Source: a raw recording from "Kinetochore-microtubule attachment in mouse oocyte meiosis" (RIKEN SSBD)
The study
The authors ask how the stability of attachments between kinetochores and microtubules is regulated in space and time during meiosis I in mouse oocytes, looking at Aurora B/C kinase, the phosphatase PP2A-B56 and the stretching of bivalents (paired homologous chromosomes).

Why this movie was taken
It is one of a set of recordings of oocytes expressing 3mEGFP-PP2A-B56ε, made to follow this phosphatase subunit in living oocytes with or without monastrol, a kinesin-5 inhibitor that interferes with bipolar spindle formation. The file name contains 'monastrol', but the set mixes conditions and this oocyte's treatment is not recorded. Left panel: fluorescence, maximum projection of 25 planes 1 µm apart; green is the fusion, magenta is not named and marks chromosomes or kinetochores. Right panel: transmitted light, middle plane only, so the panels do not show the same depth. Field 30 µm, 0.068 µm per pixel. 44 frames, about 15.1 min apart, 0 to 647.6 min; the meiotic stage at time 0 is not recorded. Ten frames are missing and black. Whole-field jumps are probably re-centring. Images are smoothed, with fixed contrast per channel, so weak green may be mostly background; bleaching is uncorrected.

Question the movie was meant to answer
Where is PP2A-B56ε over time in the oocyte, does its signal at kinetochores change, and how are the chromosomes arranged meanwhile?

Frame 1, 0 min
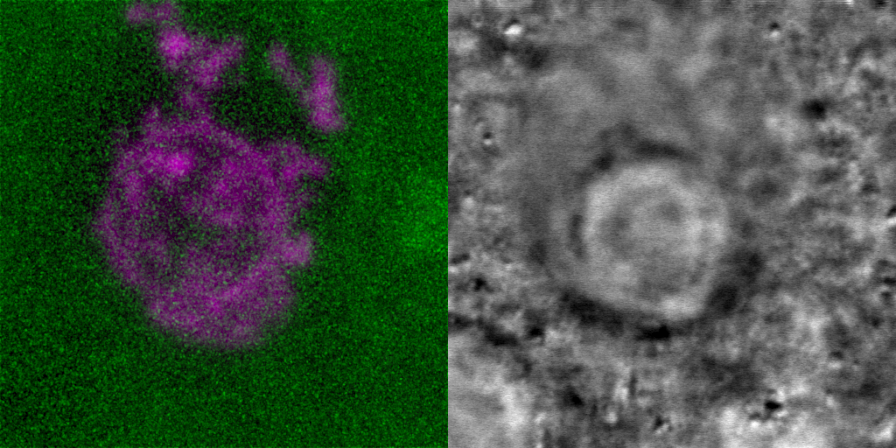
The mouse oocyte is still in prophase I arrest, or only just leaving it, because its nucleus (the germinal vesicle) appears intact. Transmitted light shows a large round nucleolus beside smooth, granule-free nucleoplasm. The chromosome marker coats the nucleolus as a shell with brighter clumps, and decondensed strands extend into the nucleoplasm. This resembles the surrounded-nucleolus state known from fully grown oocytes, so individual bivalents cannot yet be counted.

PP2A-B56ε is diffuse in the cytoplasm and weaker in the nucleoplasm between the strands, suggesting that the nuclear envelope still largely keeps the fusion out. No kinetochore foci stand out, although weak signal here may be mostly background.

Once the envelope breaks down, bivalents normally condense and microtubules assemble around them into a spindle that slowly becomes bipolar. Kinetochores first attach loosely or wrongly. In other work, Aurora B/C phosphorylates kinetochore proteins and destabilises these attachments, while PP2A-B56 opposes it; as spindle forces stretch the bivalents, attachments stabilise. The experiment asks when B56ε reaches kinetochores and whether its level follows this stretching. Monastrol, by blocking kinesin-5, would limit bipolarity and stretch, but whether this oocyte received it is unknown.

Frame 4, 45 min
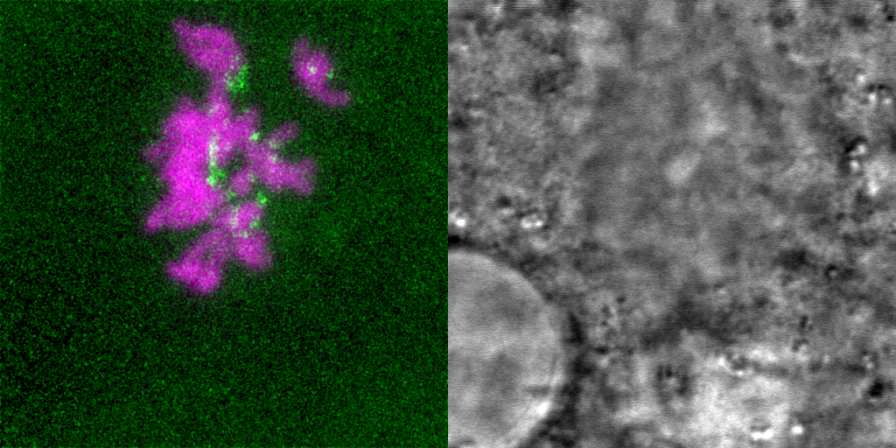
The oocyte has left prophase arrest and entered early prometaphase: the nuclear envelope has broken down and the chromatin has condensed. The nucleolus and its chromatin shell are gone, replaced by compact, bright chromosome arms in an irregular clump with one separate body, probably a bivalent. The diffuse PP2A-B56ε no longer shows a nuclear exclusion zone, as expected once the envelope opens.

PP2A-B56ε now forms distinct foci on the chromosomes. Many line the inner face of the clump or its gaps, and the separate body carries a focus too. They are probably centromeres or kinetochores; mouse chromosomes are telocentric, so arms would splay away from them. In other work, BubR1 at kinetochores and shugoshin at pericentromeres recruit B56, but these sites cannot be separated here. The inward grouping may reflect microtubules gathering kinetochores or centromere clusters inherited from around the nucleolus. Recruitment thus precedes any visible alignment or bivalent stretching. The smooth sphere nearby lacks chromatin, so it is not a nucleus.

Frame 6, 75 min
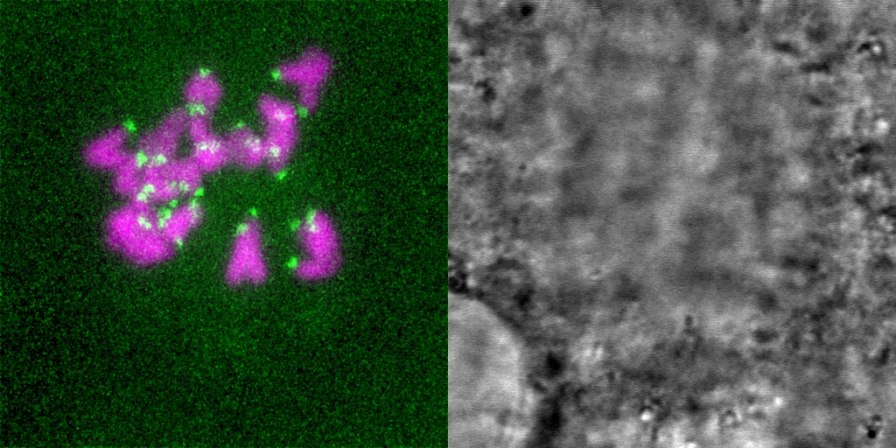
The chromosomes are individualising in prometaphase: by 60 min, two compact bodies, probably bivalents, lie apart from the main mass, and by 75 min that mass has opened into separable lobes. Continuing condensation and microtubule forces probably both contribute, although microtubules are not labelled.

PP2A-B56ε foci have become brighter and more discrete, mostly by 60 min, which suggests further recruitment or more compact binding sites. The isolated chromosomes strengthen the centromere/kinetochore reading, because one carries paired foci at its narrow tip with its arms splaying away, as expected for telocentric homologues.

Many foci on the outlying bivalents face the chromosome-free space between them. On some, both kinetochore regions point the same way; on another, the foci sit at two tips about 3 µm apart in projection. This could reflect kinetochores contacting a central microtubule mass, normal in early prometaphase, or a monopolar spindle under monastrol. There is no plate or shared stretching axis, so the strong B56ε signal precedes biorientation.

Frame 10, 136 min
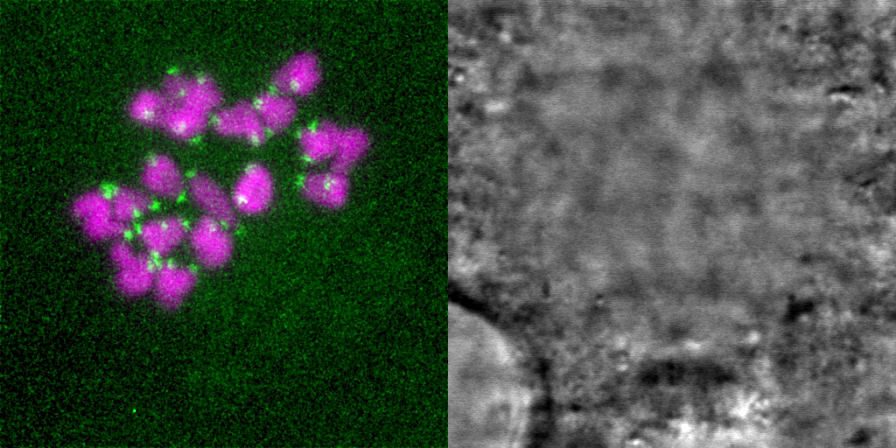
The oocyte is still in prometaphase, and its chromosomes have largely resolved into compact, rounded bodies, with gaps now dividing much of the former main mass. Roughly 17 or 18 can be told apart in projection, close to the 20 bivalents expected in mouse. Most separation is visible by 105 min; the bodies then shift and become plumper, probably through continued condensation and microtubule pushing and pulling, with no sustained elongation that would suggest bivalent stretching.

PP2A-B56ε stays in discrete foci at chromosome tips or edges, so its recruitment continues without alignment. Foci look somewhat weaker at 136 min, but bleaching, depth and overlap could explain this.

Kinetochore orientation remains mixed: some bivalents carry foci at opposite ends, while in one group several foci face a shared gap, perhaps around local microtubules. A bivalent now occupies the formerly empty centre, weakening, though not excluding, the idea of one central microtubule mass. The lack of a plate fits either slow normal spindle assembly or monastrol.

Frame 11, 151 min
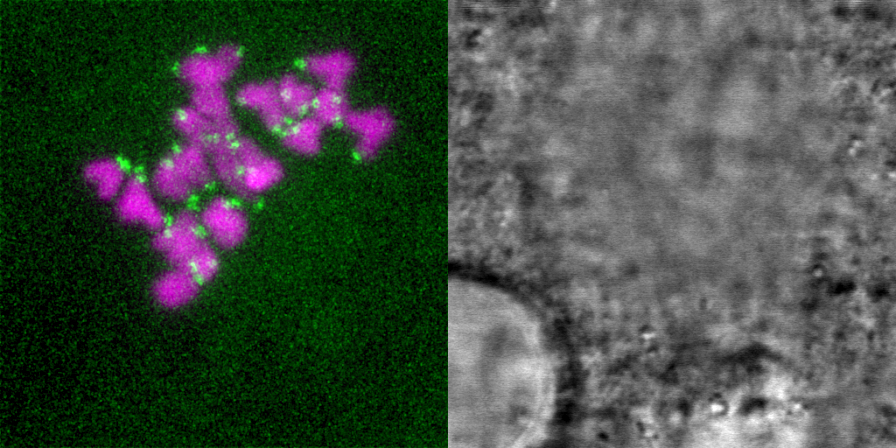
The chromosomes are being regrouped within prometaphase rather than aligned. The spaced-out bodies of 136 min have drawn into an irregular chain and a separate cluster of about five, with no shared axis or plate. Individual bivalents cannot be followed confidently across this 15 min gap, but their changed relative positions go beyond a field shift and suggest active microtubule forces.

Several bivalents now taper toward PP2A-B56ε foci, as if pulled locally at their kinetochores, while others remain rounded. This could be early tension or just a changed viewing angle, and it is not evidence of sustained stretching between opposite poles. In the separate cluster, many foci gather on the inner side with arms pointing outward, probably around a local microtubule focus. Mouse oocytes build spindles from many organising centres, so this fits normal assembly as well as monastrol.

B56ε remains clearly at these sites, often as close pairs, so the slight dimming at 136 min has not become a steady loss.

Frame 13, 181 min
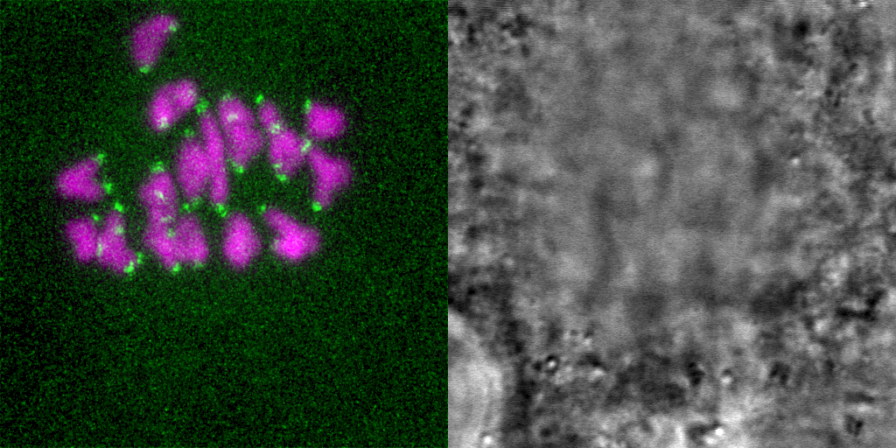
Some bivalents are now being pulled from opposite ends, the first good evidence here of biorientation and stretching. By 166 min one bivalent has become a narrow rod with PP2A-B56ε foci at its two tips, about 7 µm apart in projection. At 181 min a similar rod, probably the same one, lies beside several moderately elongated bivalents with foci near opposite ends, about 5 µm apart. Their roughly shared direction suggests that a common spindle axis is emerging, which weakens the monopolar reading, although incomplete kinesin-5 inhibition remains possible.

Congression is incomplete: one bivalent lies well away from the rest, another at the side has both foci facing the same way, and several remain rounded or tilted. The spindle is therefore probably still organising, with uneven attachment among bivalents.

B56ε persists at both ends of the stretched bivalents, so early stretching does not visibly remove it. There it could help stabilise attachments by opposing Aurora B/C, but neither kinase activity nor attachment is shown.

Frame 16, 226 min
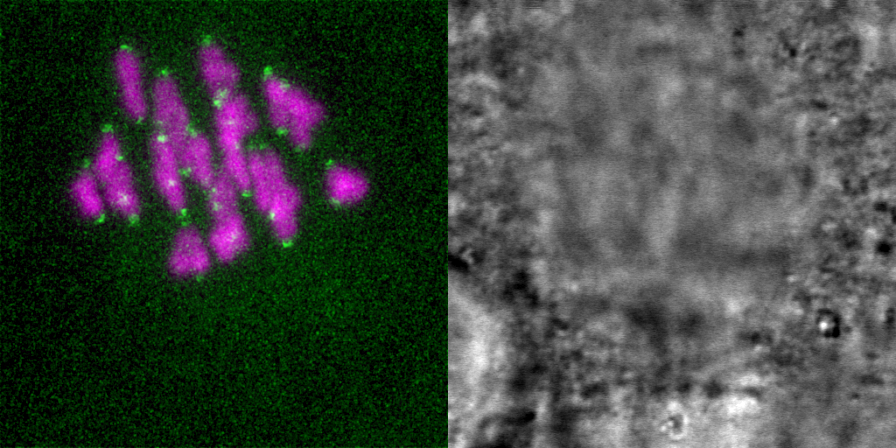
Most bivalents have now come under opposed pulling along one shared axis, so the oocyte has probably built a functionally bipolar spindle. At 196 min elongated and rounded bivalents are still mixed; by 211 min many are narrow and nearly parallel, and this order persists at 226 min. Many carry PP2A-B56ε foci at opposite ends, typically about 5 µm apart in projection. Biorientation has thus spread from a few bivalents to most, roughly 3 h after envelope breakdown. This argues strongly against sustained monopolarity, although weak or reversed kinesin-5 inhibition remains possible.

Stretching comes before congression here: bivalents remain staggered along the axis, some nearly end to end, with no compact plate. In other work, mouse bivalents likewise stretch first and then align at the equator (PMC12457643). The outlying bivalent of 181 min had moved closer by 196 min. A compact one at the side has foci near its two ends, only about 2.7 µm apart but roughly along the shared axis, so it may be bioriented under low tension or tilted in depth.

B56ε persists on stretched bivalents. Foci have dimmed by about 15% since 181 min, but the surrounding cytoplasm has dimmed as much, so this is not evidence of tension-dependent loss.

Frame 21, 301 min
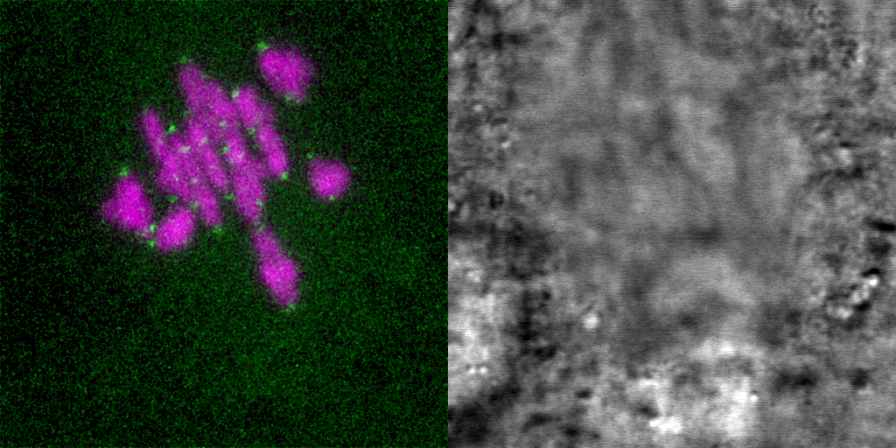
The bipolar spindle is now starting to congress the bivalents, about 4.5-5 h after envelope breakdown, but has not made a metaphase plate. By 286 min the central group has packed closer along the shared axis. At 301 min a long bivalent protruding toward one pole has apparently joined it, while another lies farther out toward the opposite pole. That outlier is still elongated, so it is probably under opposed pulling but off-centre. Movement is therefore uneven, perhaps reflecting attachment turnover or unbalanced forces; residual kinesin-5 inhibition remains possible.

At least four bivalents remain at the sides, several of them rounded. In other mouse oocytes, bivalents in the inner part of the spindle also stretch earlier than those at its outside (PMC12457643). The compact one still has foci on nearly opposite sides, about 3 µm apart, consistent with low tension or tilt in depth.

PP2A-B56ε persists, but its foci have lost about a quarter of their contrast since 226 min, while the surrounding cytoplasm has barely dimmed. General bleaching alone therefore explains the drop poorly, and reduced recruitment as attachments mature is plausible. However, the unstretched bivalents show no clearly stronger signal, so the drop is not tied to stretching bivalent by bivalent.

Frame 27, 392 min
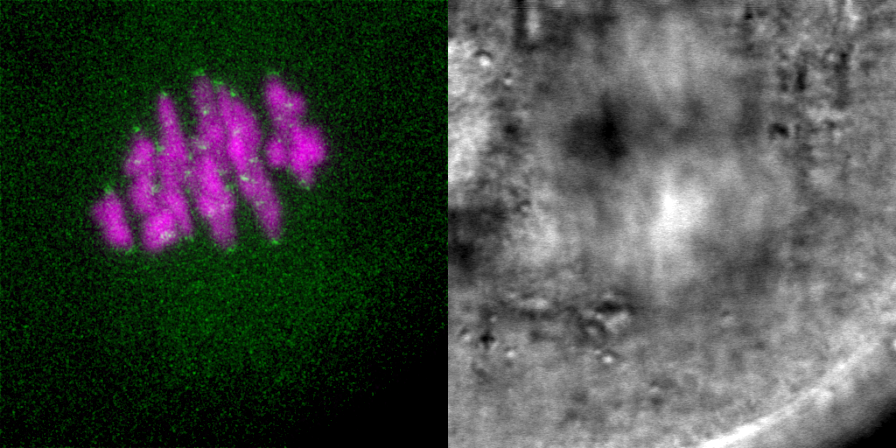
The spindle has now gathered its bivalents into a broad, loose metaphase-like plate, about 6 h after envelope breakdown. Congression is fastest at first: by 316 min the axial outlier has apparently rejoined, and the side bivalents close in by 331 min. Balance remains imperfect, because at 361-377 min a bivalent shifts toward one pole, and it appears to be back in the plate by 392 min. A few short or rounded bivalents still sit at the plate's edges.

The oocyte cortex enters view from 361 min and draws nearer while the chromosomes stay similarly placed in the field. The spindle is therefore probably migrating, roughly along its axis, toward the cortex, as actin is known to drive before polar body extrusion; cell rotation or a changed depth could mimic this.

PP2A-B56ε foci persist at bivalent tips on both faces of the plate, and their contrast stays within about 15% of its 301 min level. The earlier drop has thus levelled off during congression, so gathering into a plate does not visibly remove more B56ε from kinetochores.

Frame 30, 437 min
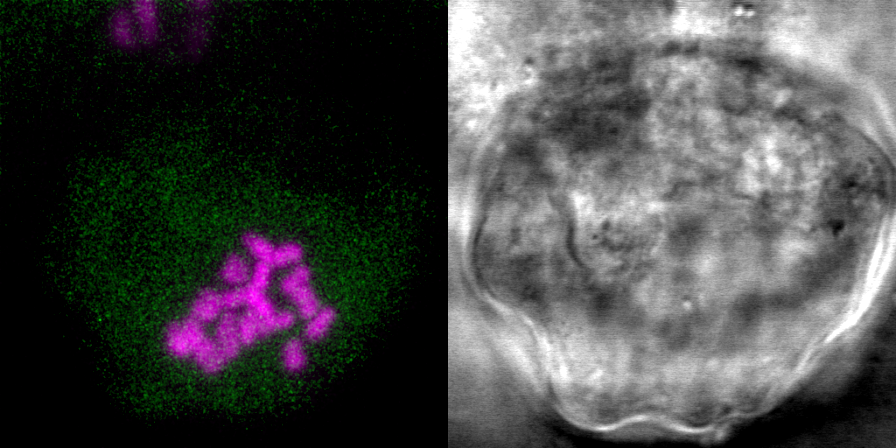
The oocyte has most likely entered anaphase I and is forming its first polar body. At 407 min the bivalents still form a loose plate, stretched along the spindle axis, with clear PP2A-B56ε foci, and the cortex is closer, supporting spindle migration. By 437 min there are two chromosome sets, about 14 µm apart between edges in projection. One lies in a wrinkled, membrane-bound outline roughly 25-28 µm across, filled with the fusion over about 18-23 µm; the other is cut off by the field edge. The outlined body is probably the polar body or the protrusion that will become it, although it is large: protrusions reach about 18 µm in height in other mouse oocytes (PMC6168559). Separation falls in this unseen half hour, about 6 to 7 h after envelope breakdown, so lagging chromosomes cannot be assessed, and completed cytokinesis is not shown.

The set in the outlined body is an irregular cluster of short rods, probably separated homologues no longer under opposed pulling. It lacks B56ε foci above noise, although its rods are sharp and diffuse fusion surrounds them. This abrupt loss suggests release at anaphase, as expected if kinetochore recruitment through BubR1 falls; the other set is too incomplete to compare.

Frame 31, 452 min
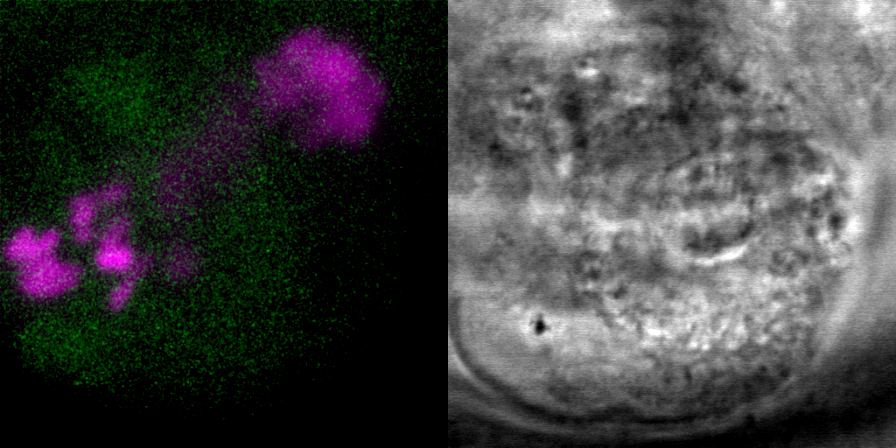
The two chromosome sets remain apart after anaphase I, now about 10 µm between edges in projection, but a large shift or turn of the view prevents tracing which set is which. One set, now partly cut off at the field edge, contains separate, sharply condensed short rods, as expected because oocytes normally pass into meiosis II without rebuilding nuclei. The other is a smooth, broad mass of about 6 by 9 µm. It could be compacted or beginning to decondense, but blur from depth is as likely. Faint chromosome-marker haze lies between the sets; out-of-focus chromatin could produce it, so it is not good evidence for lagging chromosomes.

PP2A-B56ε forms no foci above noise even on the sharp rods, which supports loss from kinetochores after anaphase; re-recruitment for meiosis II is not visible.

Both sets appear to overlie one granular, rounded body with no clear membrane between them. Cytokinesis is therefore not shown to be complete, and neither set can yet be assigned to the polar body.

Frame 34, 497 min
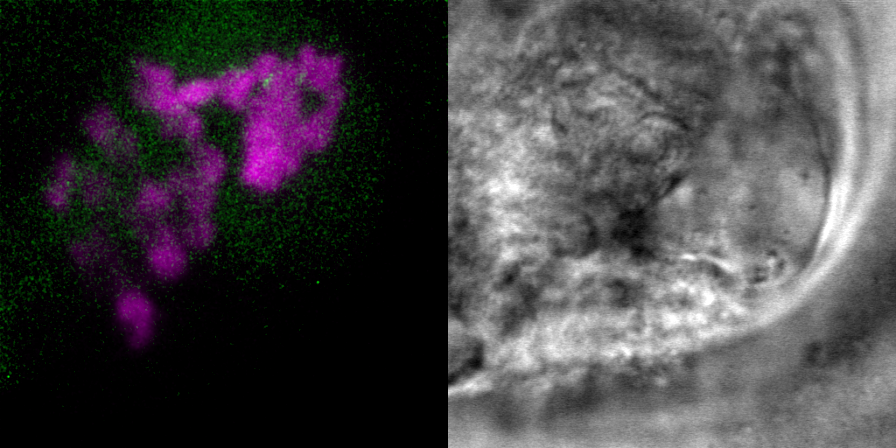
The oocyte's chromosomes remain condensed about 45 min after the last view, which fits entry into meiosis II without rebuilding a nucleus. One group is a dense cluster with gaps, about 7 by 10 µm; the other is a loose scatter of separate short bodies, some faint with depth, with no plate or shared axis. The smooth mass at 452 min was thus more likely blurred or compacted than decondensing, although the sets cannot be traced through the unseen interval.

The groups now nearly touch in projection. Cell rotation could cause this, but chromosomes coming back together after incomplete cytokinesis cannot be excluded. Transmitted light shows a smooth, rounded, partly outlined region beside granular cytoplasm, possibly a polar body, but the single plane cannot assign either group to it.

PP2A-B56ε forms a few tiny foci in the dense group, while the scattered chromosomes lack clear ones. This may be early re-recruitment to centromeres or kinetochores for meiosis II, but one frame is weak evidence.

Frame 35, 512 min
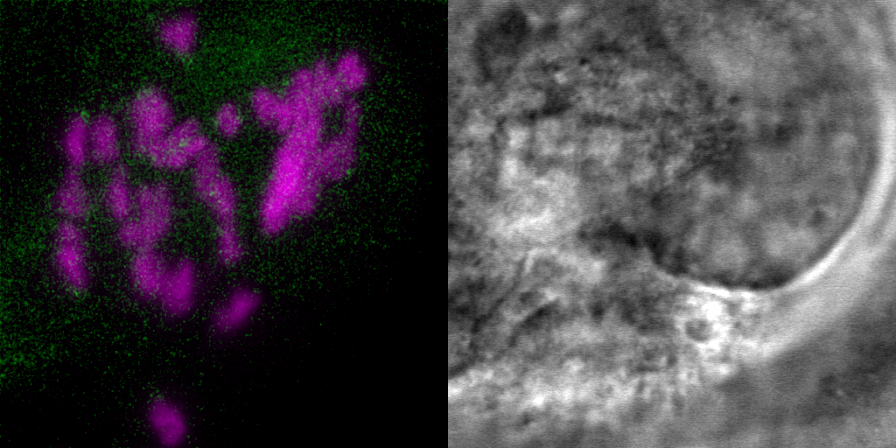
The oocyte appears to be in meiosis II prometaphase: its scattered chromosomes are now sharply separate, condensed short rods with no plate. Several lie roughly parallel, perhaps because microtubules are organising them along an axis, but one body at each extreme sits about 26 µm apart in projection, so they are far from congressed. Some of the sharper separation could come from a changed depth or turn of the cell.

The other set remains a dense, elongated mass, and a visible gap now lies between the two groups, weakening the idea that they were rejoining. A smoother, rounded, well-outlined body, probably the polar body, overlaps the dense set, while the scattered set overlies granular ooplasm. That assignment is tentative because transmitted light shows only one plane.

PP2A-B56ε forms faint foci on several scattered chromosomes, including a possible pair about 1.5 µm apart flanking one small body, perhaps sister kinetochores, although that pair barely exceeds noise. A couple of weak foci also remain in the dense set. The brightest have about half the contrast of the foci on the meiosis I plate at 407 min, so re-recruitment after anaphase is real but limited, and it is not confined to one set.

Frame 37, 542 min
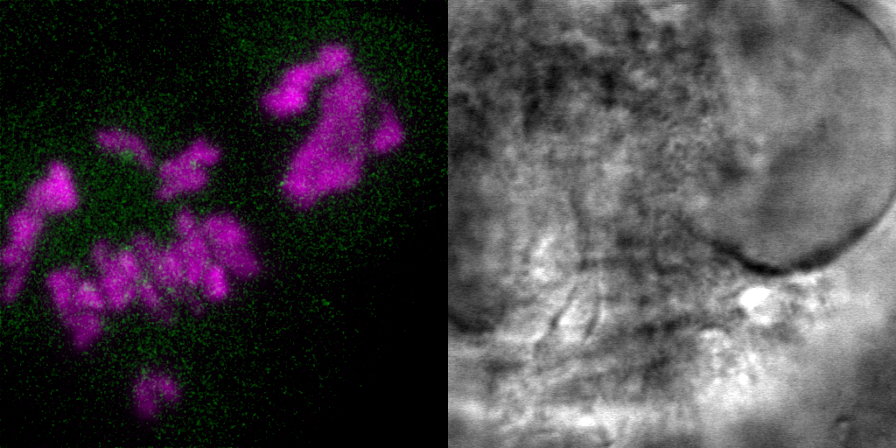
The oocyte's own chromosomes are starting to congress in meiosis II, about 2 h after anaphase I. They are still scattered at 527 min, but by 542 min many have gathered into a band about 14 µm long and 5-6 µm wide, suggesting that a second spindle is aligning them. Alignment is incomplete: a chain of chromosomes at one side, two bodies on one face of the band and one on the other remain outside it. A tilted view could exaggerate the order, and an early ring around a forming spindle would look similar.

The dense set barely changes and stays separate. It now overlies a smooth body with a sharp curved boundary, strengthening its assignment to the polar body and making reunion of the sets less likely.

PP2A-B56ε shows about eight weak foci above noise, most of them in the band. One lies on a curved outlying chromosome, facing the chromosome-free space beside the band, and the brightest is on the compact body next to it. These could be kinetochores facing spindle microtubules. Their contrast is no higher than at 512 min and about half that on the meiosis I plate, so early alignment brings no clear rise in recruitment.

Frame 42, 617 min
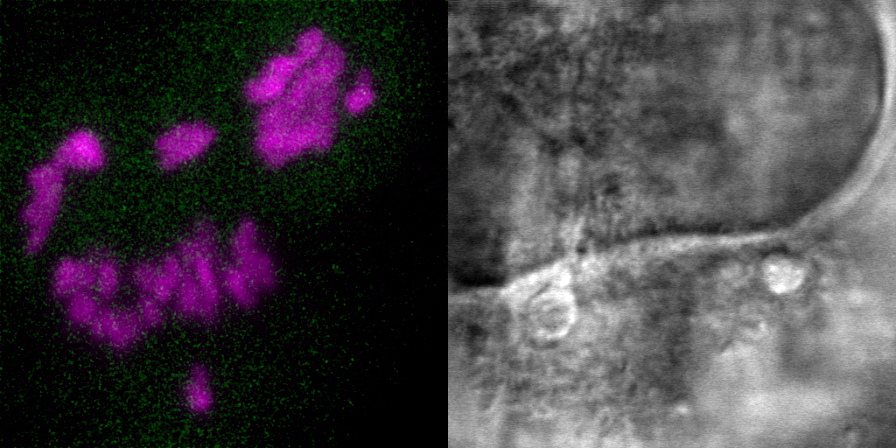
The oocyte's meiosis II congression is unsteady, and the forming band loosens rather than tightens. At 557 min the curved body on one face and the single body on the other are gone, and may have joined the band; the compact body remains outside it. By 602 min the band has become clumped with two chromosomes projecting from one face, and at 617 min it is a loose arc with one body about 3 µm outside. Weak or unbalanced attachments could cause this, as could tilt of a forming spindle.

The side chain and compact body move little relative to the dense set while the band rearranges. At 557 min they share a rounded, fusion-containing lobe with the band, apart from the lobe around the dense set. By 602-617 min their lobe is continuous with that of the dense set, and a boundary in transmitted light runs between all three and most of the band. They may therefore share the polar body, beyond the second spindle's reach; the earlier view and the single plane leave this open. The dense set's internal gap narrows, through compaction or rotation.

PP2A-B56ε still forms about eight foci at 557 min, on the compact body, the chain and the band, though the whole fusion signal is brighter in that view. Only marginal foci remain at 602 min and none at 617 min, so recruitment is not visibly sustained, although bleaching could hide weak foci.

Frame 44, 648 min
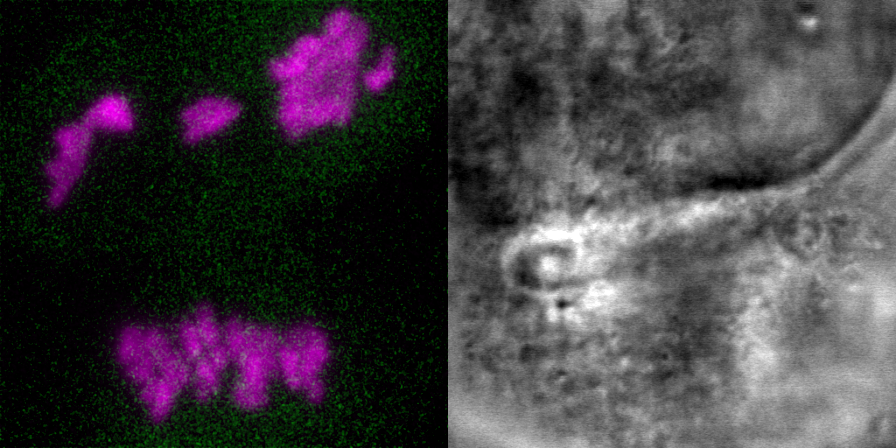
The oocyte's meiosis II chromosomes have now gathered into a plate-like band, roughly 3.5 h after anaphase I. The loose arc of 617 min has straightened to about 14 µm long and 6 µm thick, and no body remains outside it on the oocyte side. A turn of the spindle could add to the apparent order.

Relative to the dense set, the band has shifted about 7 µm deeper into the oocyte, to where the outlying body had been. That chromosome has probably joined the plate, perhaps as the spindle moved or turned. The dense set, side chain and single body keep their spacing, and all lie beyond the cell boundary, strengthening the case that they share the polar body. Together they cover about 74 µm² in projection and the band about 69 µm², so nothing here points to grossly unequal segregation, although overlap hides chromatin in the dense set.

PP2A-B56ε shows no clear kinetochore foci on the aligned chromosomes, only specks near noise. Meiosis II alignment thus occurs without the visible enrichment seen in meiosis I, but bleaching prevents concluding that recruitment is absent.

